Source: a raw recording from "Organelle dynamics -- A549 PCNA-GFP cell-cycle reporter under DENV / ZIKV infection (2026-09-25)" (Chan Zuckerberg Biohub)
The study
Live A549 human lung adenocarcinoma cells, endogenously tagged with PCNA-GFP, were left uninfected or infected with Dengue or Zika virus at MOI 5 (70,000 cells seeded per well) and imaged in 3D on the mantis correlative label-free and light-sheet microscope. PCNA-GFP reports the cell cycle: it marks DNA replication foci in S phase.

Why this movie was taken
It is one of 33 fields of the uninfected control, for comparison with 33 fields per virus. Nobody chose it for what it shows. Left: PCNA fluorescence (white), a projection that may not span the cells' whole depth, reduced in size, gamma 0.55, fixed contrast; the brightest parts can saturate. Right: label-free phase of the same field, one plane. 91 frames, 30 min apart, from 3 h to 48 h after the other wells were infected; 0.227 µm per pixel. No correction for bleaching, drift or focus was added. Machine-predicted nucleus and membrane channels are not shown. Fields of one well can overlap and are not independent replicates.

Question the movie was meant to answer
Without virus, how do PCNA signal and pattern, cell division, and cell shape and number behave over these 45 h, as a baseline for the infected wells?

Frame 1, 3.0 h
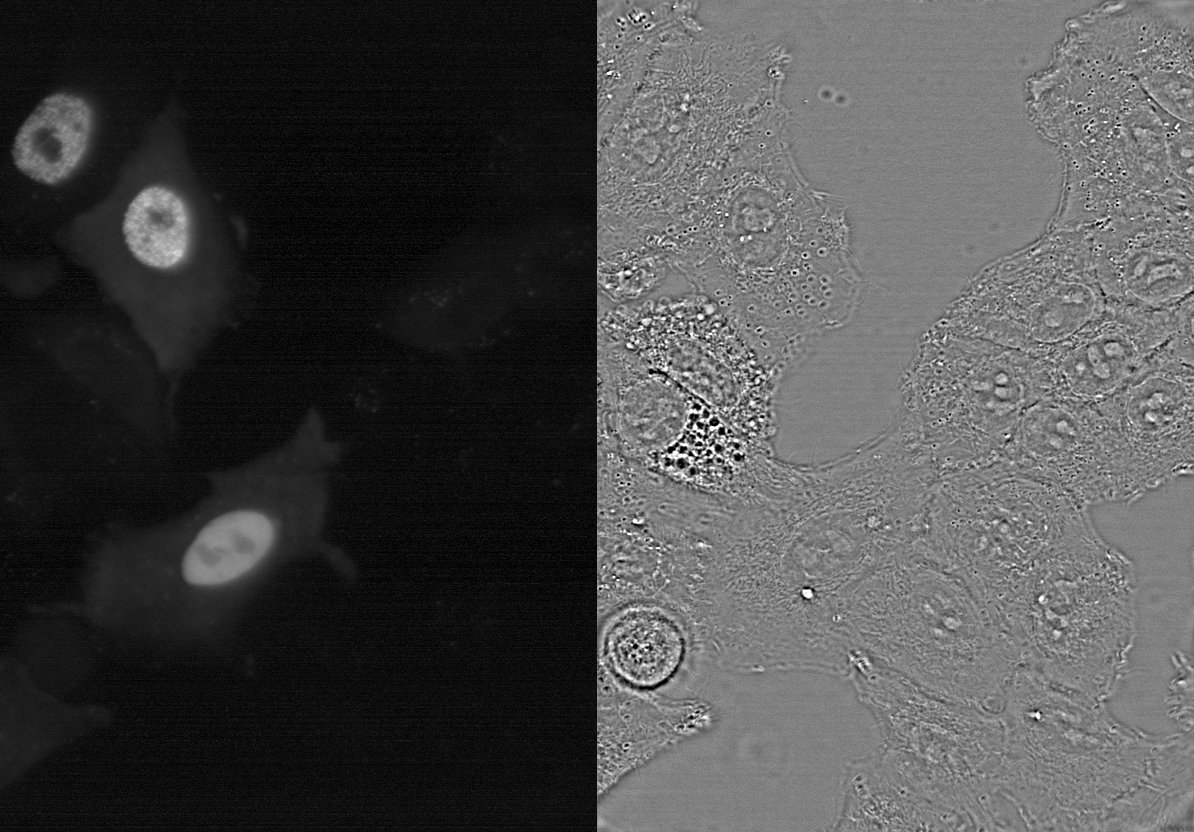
These A549 cells, an epithelial line from a lung adenocarcinoma, grow as a spreading, dividing sheet. PCNA is the sliding clamp that rings DNA and tethers polymerases at replication forks. Known behaviour elsewhere: it is diffuse in the nucleus in G1 and G2, gathers into foci in S phase, and spreads through the cell once the nuclear envelope breaks down in mitosis. Following it for 45 h without virus shows how these cells cycle, divide and fill space, the baseline for judging Dengue or Zika effects.

Now the cells are out of step with each other. Two neighbouring nuclei are replicating: PCNA forms many fine grains throughout the nucleoplasm but not the nucleoli, which fits early to mid S phase. A third nucleus holds smooth PCNA around dark nucleoli, so it is in G1 or G2; one frame cannot say which. Most cells seen in phase show little or no nuclear PCNA-GFP, probably because the tagged population is mixed, so the reporter follows only a minority.

The sheet is flat and subconfluent, with nucleoli visible and open gaps left to colonise. One cell is rounded, either mitotic or detaching, and another is packed with large droplets or vacuoles, so uninfected cells already vary.

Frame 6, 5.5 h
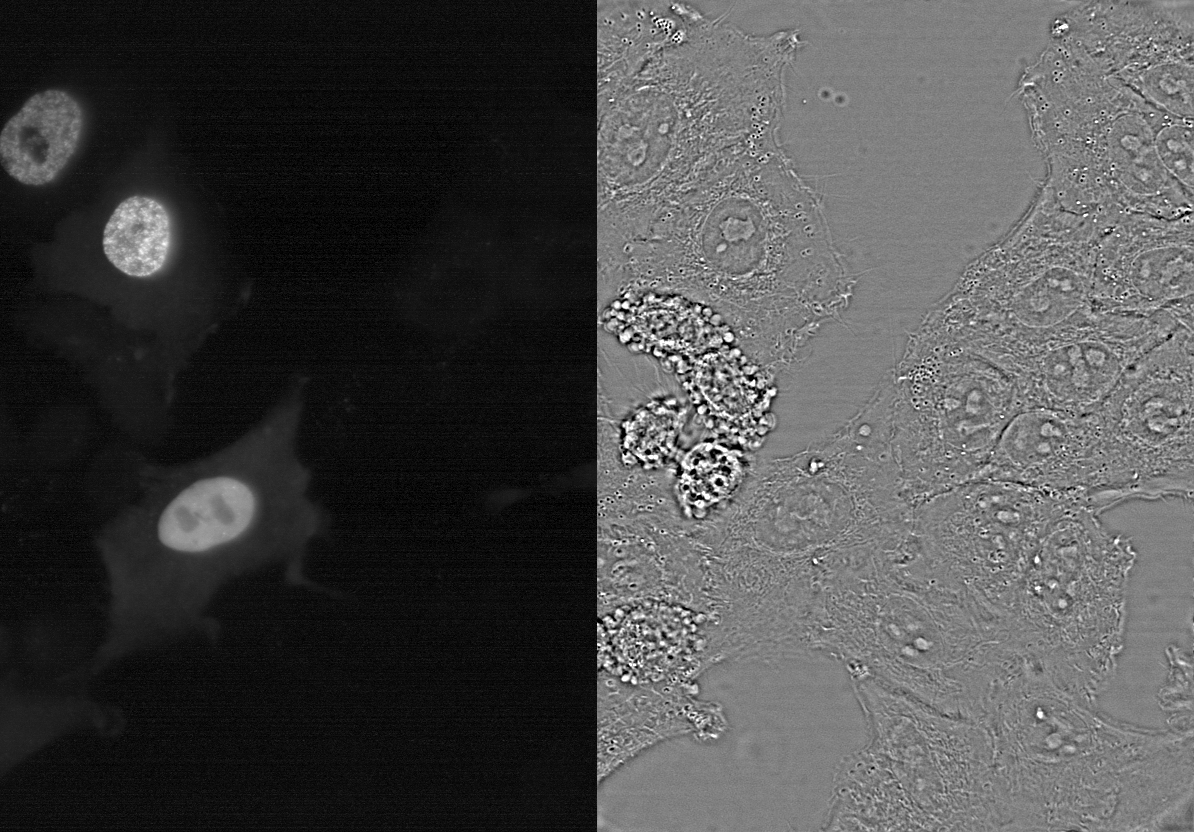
Three cells on one side of the sheet divide within about an hour, so this untreated culture is actively proliferating. The rounded cell I could not classify earlier was mitotic: it stayed round from 3.0 to 4.5 h and was two cells by 5.0 h. Its granular neighbour went from flat at 4.0 h to round at 4.5 h and a pair at 5.0 h. The droplet-laden cell rounded at 5.0 h and had split by 5.5 h, so its load did not block division; most large droplets seem to have gone to one daughter. The daughters' blebbed surfaces are probably a brief cortical effect of mitotic exit and re-spreading, not apoptosis, but later frames must confirm this. All three had little PCNA-GFP, so only phase reveals their divisions clearly.

Replication continues in both S-phase nuclei. One gathers PCNA into fewer, brighter, coarser foci, as expected when S phase advances. The smooth nucleus shows perhaps a first tiny spot at 5.5 h, too little to call S-phase entry.

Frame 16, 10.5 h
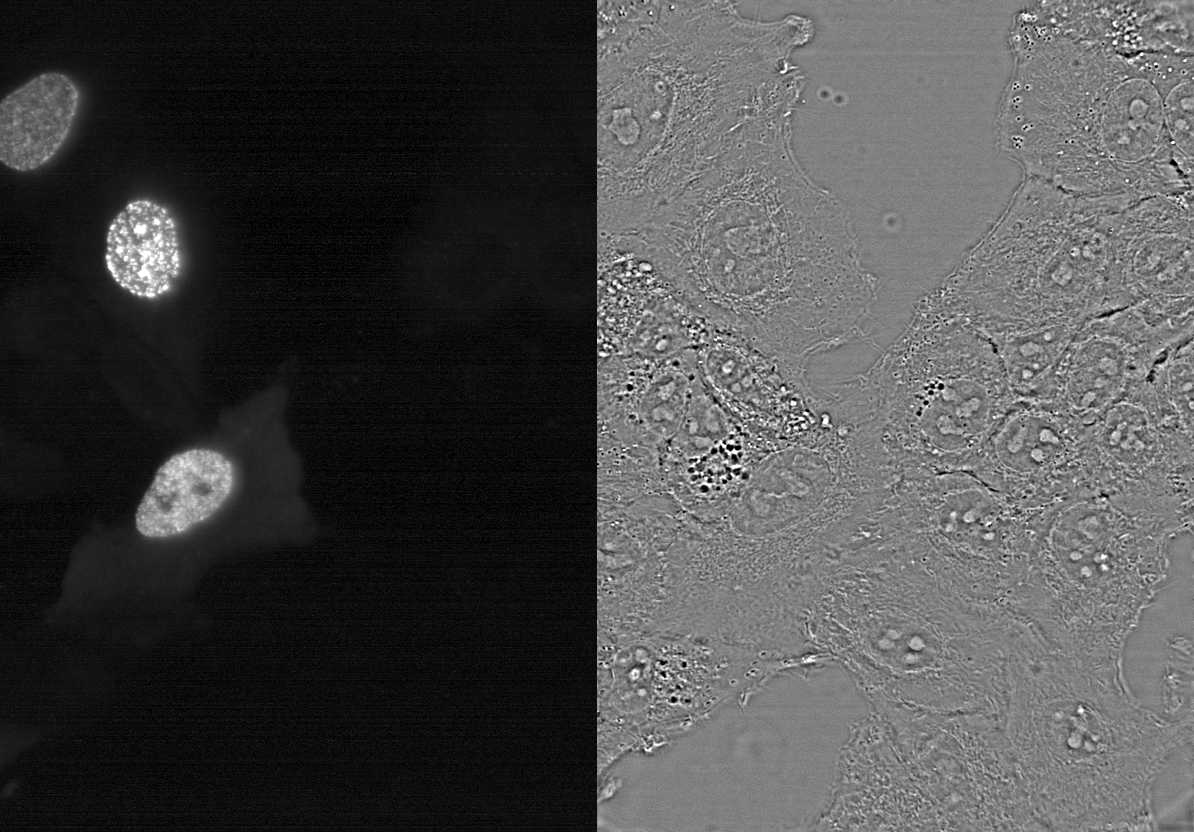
The smooth-nucleus cell starts replicating its genome: its even PCNA at 5.5 h breaks into foci at 6.0 h, distinct by 6.5 h, and becomes a dense field of finer grains by 8.5 to 10.5 h. This places it in G1 earlier and makes the tiny spot at 5.5 h a plausible first sign of S-phase entry. Loading is fast, probably because many origins fire together once S-phase kinases activate them.

Its neighbour moves on to mid or late S. PCNA lines the nuclear rim by 9.0 h and forms larger clumps by 10.5 h, fitting a known shift toward late-replicating heterochromatin. The third nucleus stays finely grained, but its nucleolar voids have filled in.

The blebbed daughters have flattened again with intact nuclei, supporting mitotic exit rather than apoptosis. Across the gap an unlabelled cell divides while staying fairly flat: its nucleoli vanish at 6.0 h, it contracts at 6.5 h and is two cells by 7.0 to 7.5 h. A second nearby has condensed chromatin at 9.0 h, blebs at 9.5 h and is flat at 10.0 h, probably another division. Cells bordering the main gap advance and narrow its lower end, with brief edge ruffling, so spreading as well as division fills the space.

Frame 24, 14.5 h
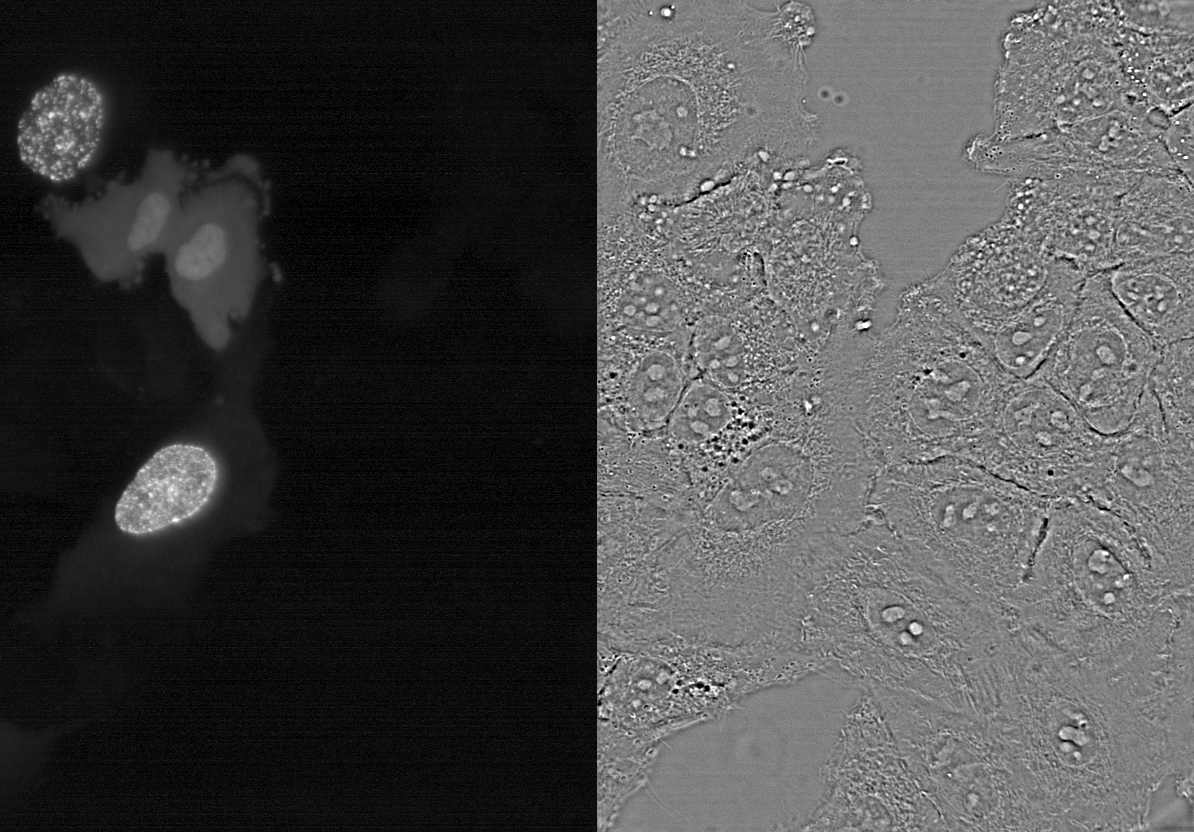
One tagged cell runs from late S phase through G2 and mitosis. Its coarse PCNA clumps, still bright at 11.0 h, are almost gone by 12.0 h, leaving smooth nucleoplasm, a dark nucleolus and a few spots that are probably the last replication sites. PCNA is probably released as the final DNA is copied and clamps are unloaded. By 14.0 h the cell has rounded on retraction fibres and PCNA fills it evenly, so the nuclear envelope has opened; the drop in brightness is probably mostly dilution, not loss. At 14.5 h two daughters are already spreading, with nuclei only modestly brighter than their cytoplasm, as expected if re-import has just begun. G2 was thus short, two hours at most, while S lasted at least about 8.5 h.

The other two nuclei keep replicating: the upper one gathers coarser foci, and the later starter gains a beaded rim as its nucleolar voids fill. Across the gap two almost PCNA-negative neighbours divide half an hour apart. One, broad and flat at 12.5 h, is round on retraction fibres at 13.0 h and two cells at 13.5 h; the other is round at 13.5 h and a blebbing pair at 14.0 h. By 14.5 h their daughters have flattened and show nucleoli again.

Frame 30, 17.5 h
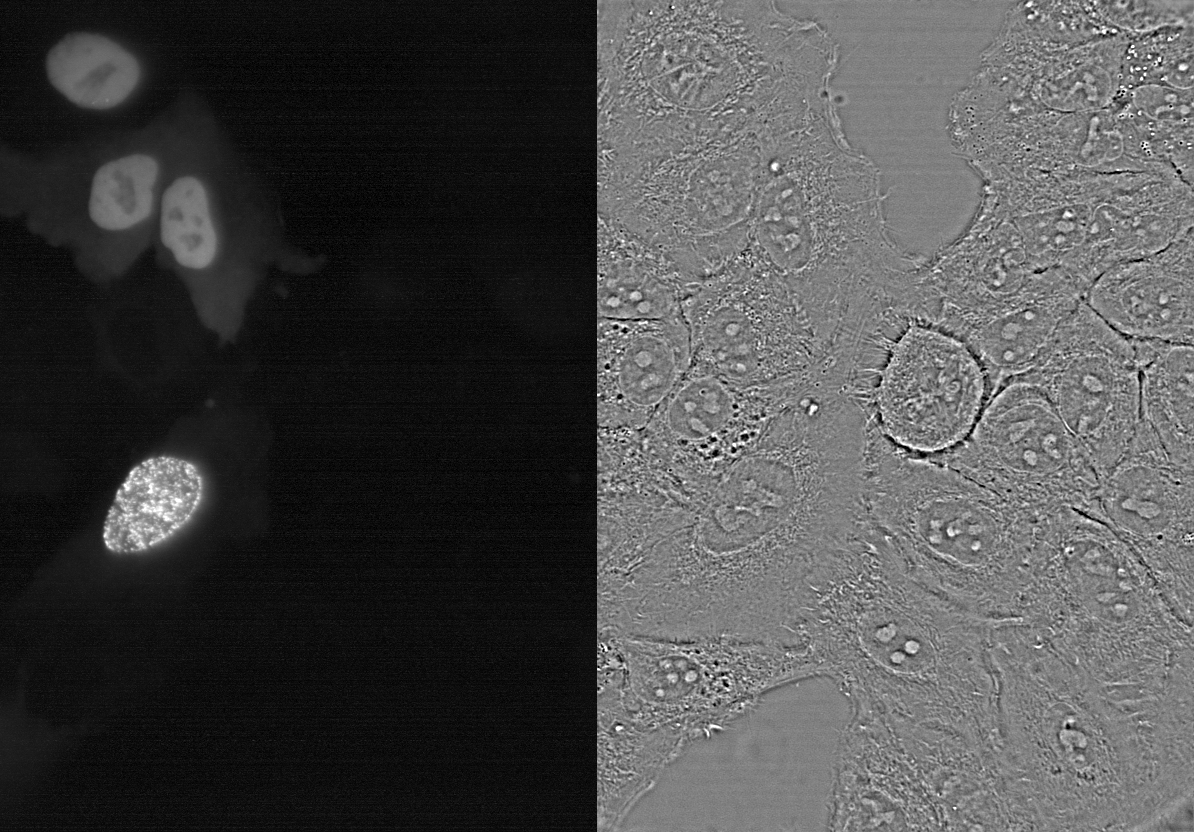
The upper tagged cell finishes copying its genome and enters G2. Its PCNA gathers into fewer, larger clumps up to 15.5 h, is nearly smooth with a few peripheral spots by 16.0 h, and has no clear foci at 17.0 h. Having been in S at 3.0 h, it took at least 12.5 h, against a last collapse of about an hour, probably because the remaining late domains finish almost together and their clamps unload. It has not yet rounded for mitosis.

The two new daughters settle into G1: nuclear PCNA rises against a dimming cytoplasm, nuclei enlarge and dark nucleoli reappear by 15.0 to 15.5 h, fitting resealed envelopes, re-import and nucleolar rebuilding. Neither shows foci. The later starter coarsens its foci, still in S about 11 h after entry.

An unlabelled cell by the gap, flat at 17.0 h, is round on retraction fibres at 17.5 h, probably entering mitosis. Spreading cells narrow the upper gap, their blebbed margins now smooth.

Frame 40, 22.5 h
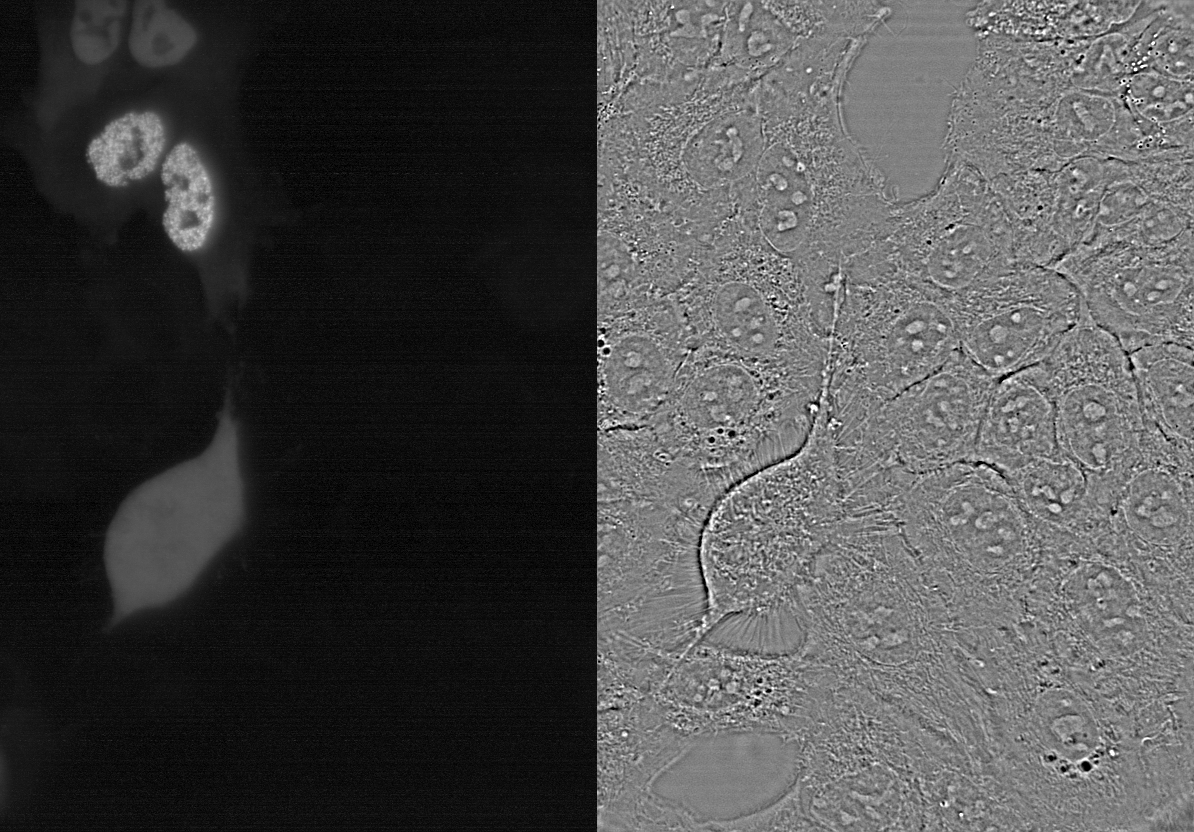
The tagged cells now show the whole cycle in overlapping pieces. The later starter finishes S phase: its foci coarsen into large clumps by 19.0 h, only a few spots remain at 20.0 h, and PCNA is smooth at 21.0 h, so copying its genome took about 14 h. By 22.5 h PCNA fills the whole cell with no nuclear boundary, so the envelope has opened. The cell is contracting into a spindle on retraction fibres, probably held by remaining adhesions, and has not divided.

The upper cell, still with an intact nucleus at 19.0 h, had PCNA throughout at 19.5 h, was splitting at 20.0 h with two dark chromosome masses, and had two dim, foci-free nuclei by 20.5 h, after a G2 of roughly 2 to 3 h.

The daughters born near 14.5 h re-enter S an hour apart: one, whose nucleus has become lobed, shows foci at 19.5 h, while its sister is smooth until 20.0 h and filled with foci at 20.5 h. Their G1 was thus only 5 to 6 h, and sisters fire origins slightly out of step. Combining cells, a cycle takes roughly 22 to 24 h.

Unlabelled cells also divide: the one rounded at 17.5 h is a pair at 18.0 h, and another is in anaphase at 20.0 h. Both gaps shrink.

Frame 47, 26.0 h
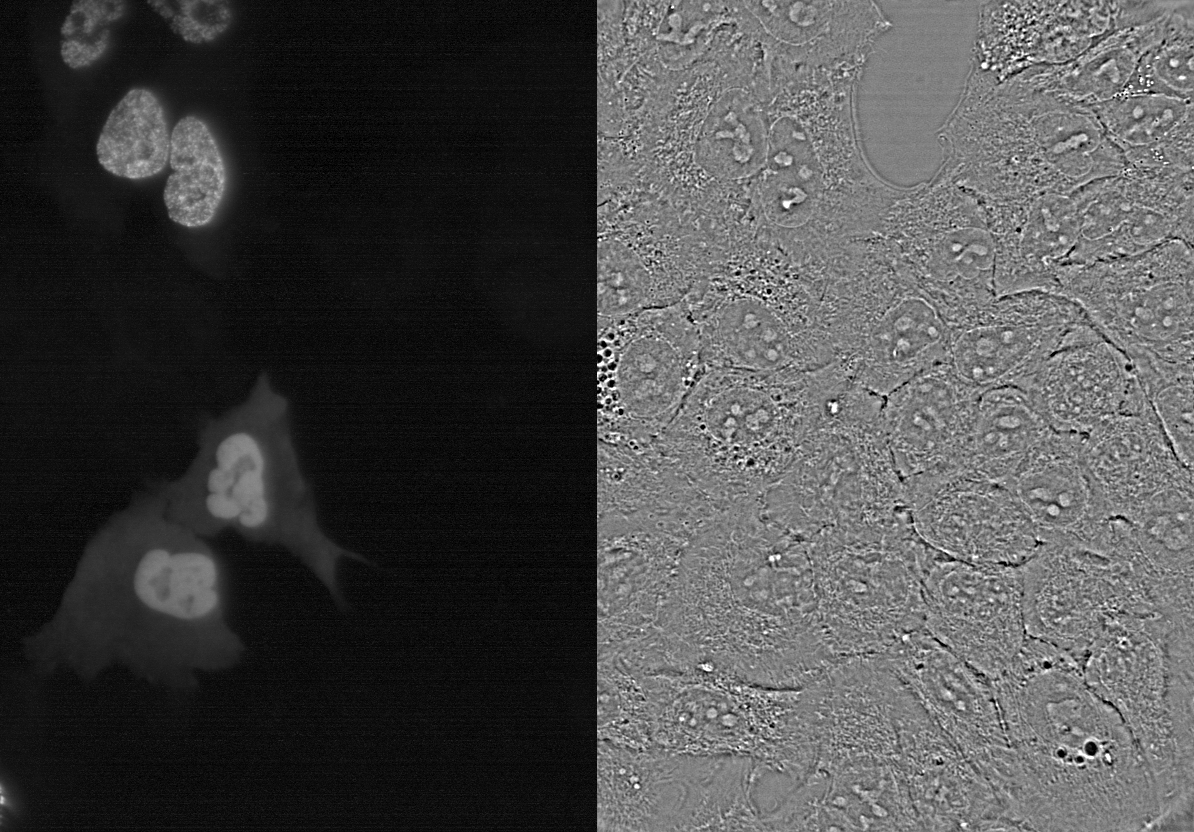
The later-starting tagged cell completes division and rebuilds two nuclei within an hour. At 23.0 h it is a pair of blebbing daughters with PCNA still throughout the cytoplasm and darker patches inside, probably condensed chromosomes that exclude it. By 23.5 h each has a PCNA-enriched nucleus, so the envelopes have resealed and import has resumed. The nuclei then brighten and enlarge around dark nucleoli while the cytoplasm dims, without foci, fitting G1. Both begin fairly round, but one is deeply lobed by 25 to 26 h and the other indented. Because this develops after division, envelope folding or cytoskeletal pressure is a likely cause, though missegregation is not excluded.

The uppermost sisters, born near 20.0 h, start replicating half an hour apart: one shows foci at 24.5 h and both do at 25.0 h, another G1 of only 4.5 to 5 h. The pair replicating since 19.5 to 20.5 h keeps its foci as its nucleolar voids fill.

Several unlabelled cells divide: one pair is round at 24.0 h, and a cluster is rounded or paired at 25.5 h and flattened by 26.0 h. Spreading cells nearly close the lower gap.

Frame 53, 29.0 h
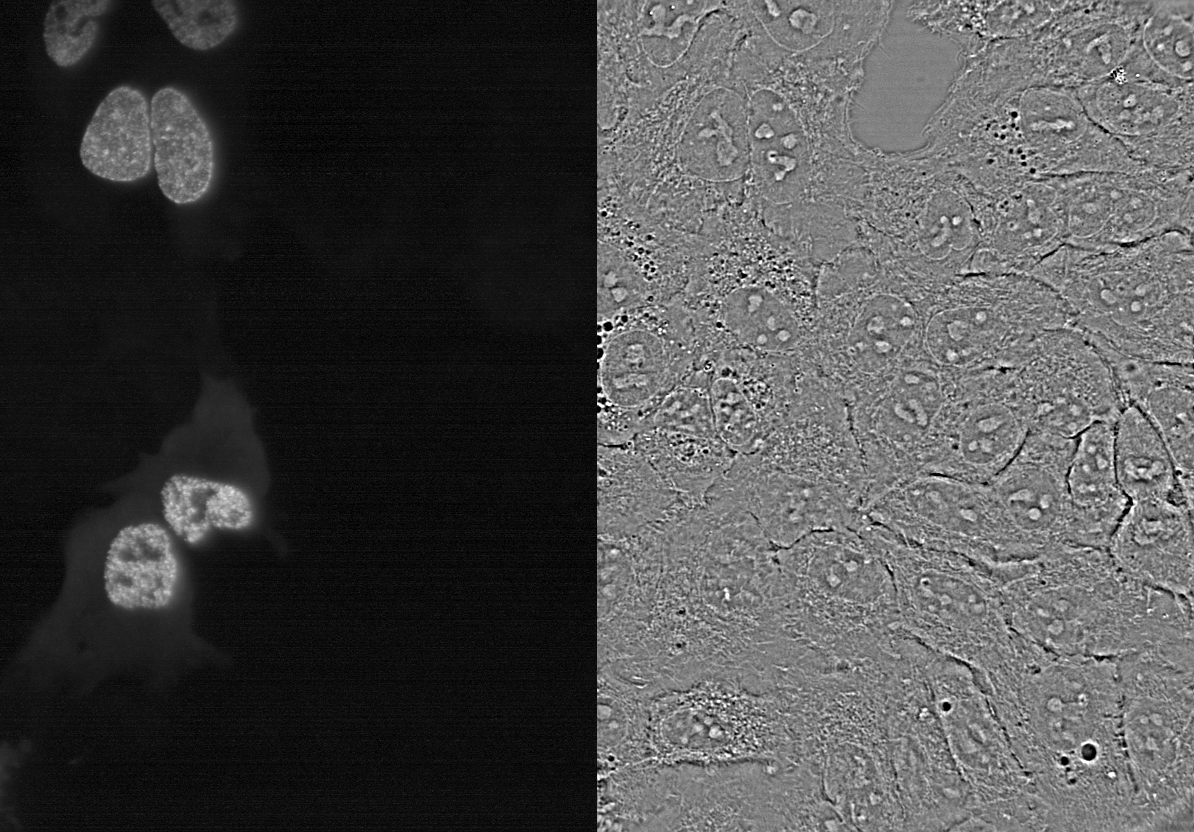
The newest tagged sisters leave G1 and start replicating half an hour apart. Both nuclei are still smooth at 27.0 h. One is filled with PCNA foci at 27.5 h while its sister stays smooth until 28.0 h, so their G1 lasted only about 4.5 to 5 h, close to the other pairs. The abrupt change fits clamps being loaded at many origins as S-phase kinase activity rises. The indented nucleus rounds out by 29.0 h. The lobed one smooths its small lobes but is still deeply bent, so its folding is only partly reversed. This favours mechanical deformation, and folding did not block S-phase entry. The lobed cell also withdraws its trailing process.

The older pair is still finely granular, about 8.5 to 9.5 h into S, and the uppermost sisters keep their foci.

A droplet-rich unlabelled cell, flat at 26.5 h, rounds on retraction fibres at 27.0 h, blebs at 27.5 h and is two flattening daughters by 29.0 h. Another unlabelled cell has probably divided by 29.0 h, and neighbours advance further into the upper gap.

